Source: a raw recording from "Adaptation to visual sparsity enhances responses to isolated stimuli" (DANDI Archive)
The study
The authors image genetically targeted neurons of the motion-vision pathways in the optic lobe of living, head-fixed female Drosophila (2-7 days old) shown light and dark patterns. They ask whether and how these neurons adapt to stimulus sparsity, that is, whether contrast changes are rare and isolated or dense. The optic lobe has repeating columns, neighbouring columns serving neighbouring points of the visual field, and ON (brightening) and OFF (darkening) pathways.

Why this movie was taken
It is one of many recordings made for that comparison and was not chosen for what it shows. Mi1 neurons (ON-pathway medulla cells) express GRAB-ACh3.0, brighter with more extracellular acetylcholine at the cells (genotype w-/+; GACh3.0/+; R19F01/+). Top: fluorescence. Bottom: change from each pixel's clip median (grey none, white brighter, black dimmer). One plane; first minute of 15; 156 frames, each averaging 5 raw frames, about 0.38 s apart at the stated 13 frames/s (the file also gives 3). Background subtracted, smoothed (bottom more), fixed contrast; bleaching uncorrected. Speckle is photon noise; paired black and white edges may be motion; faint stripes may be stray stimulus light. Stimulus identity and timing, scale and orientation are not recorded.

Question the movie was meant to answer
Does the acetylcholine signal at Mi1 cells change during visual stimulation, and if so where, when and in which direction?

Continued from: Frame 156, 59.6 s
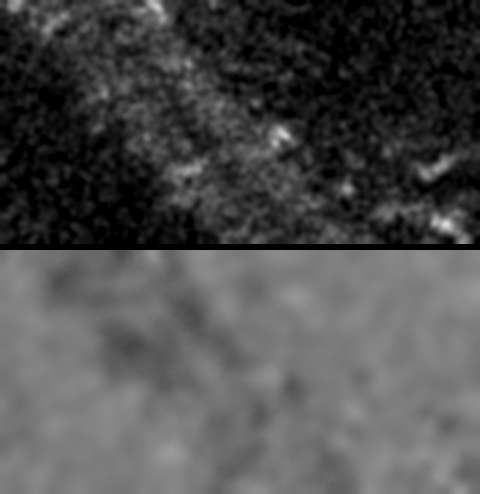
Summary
Mi1 neurons carry brightening signals through the medulla columns and are probably cholinergic, contacting T4 motion detectors (PMC5435463). The sensor on their membranes reports the balance of release, from Mi1 or cholinergic neighbours, against clearance.

The signal starts high and decays with a time constant of about one second. It then pulses seven times, at about 4.2, 6.5, 8.5, 10.4, 12.3, 14.2 and 16.5 s, roughly every 2 s; each pulse adds a third to a half of the band's typical fluorescence and is gone within about a second. The half far from the neurites usually falls first and the nearer half stays high longer. One far-half column group also brightens between pulses and stays raised from about 18.1 to 21.2 s. After the pulses end the arbors drift lower, with local rises at 26.9 to 28.1 s (far end first, then toward mid-band), 38.8 s (far end), 46.2 to 47.3 s (far end, then nearer half) and 55.0 to 56.5 s (nearer half, then far end).

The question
Yes, the acetylcholine signal changes, and the early pulses are very probably visual responses to brightening. Background speckle, the photon noise of stray display light, rises with each of the seven pulses and is quiet between and after them. Unlabelled tissue hardly changes its mean during most pulses and the neurites show no pulse, so stray light does not make the signal. Recordings from five other flies show the same two-second rhythm over the same seconds, four with this sensor and one with calcium in Tm3 cells. They also brighten near 27, 39, 47 and 56 s, so the later local rises probably share a visual cause too, although no speckle marks them here and the stimulus itself is not recorded. Bleaching cannot produce the rises but can deepen the late lows. Brief focus shifts, seen as neurite flares with loss of the bright spot, recur after about 17 s and make 20.4, 43.8, 50.0 and 58.1 s unreliable.

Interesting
1. Columns respond differently to what seems to be the same flicker: the nearer half outlasts the far half in several pulses. Uneven light, receptive-field position or local inhibition could do this; feedback from C2 cells, for example, limits and sharpens Mi1 light responses (PMC13211874). Confidence in the difference is moderate. Column maps with logged full-field flashes would test it.

2. The far-half group that rises in dark intervals and stays up after the flicker ends may receive a darkening-driven cholinergic input, a steady local image, or release spontaneously. Confidence is moderate for the signal and low for a cause. Isolated light and dark steps at that site, and silencing Mi1 release, would separate these.

3. The fall from large pulses to sparse local rises follows the end of the flicker, so it need not be adaptation, and the pulses do not clearly shrink from first to seventh. Confidence is moderate. The full 15 minutes with stimulus records would show whether responses adapt to sparse or dense contrast.

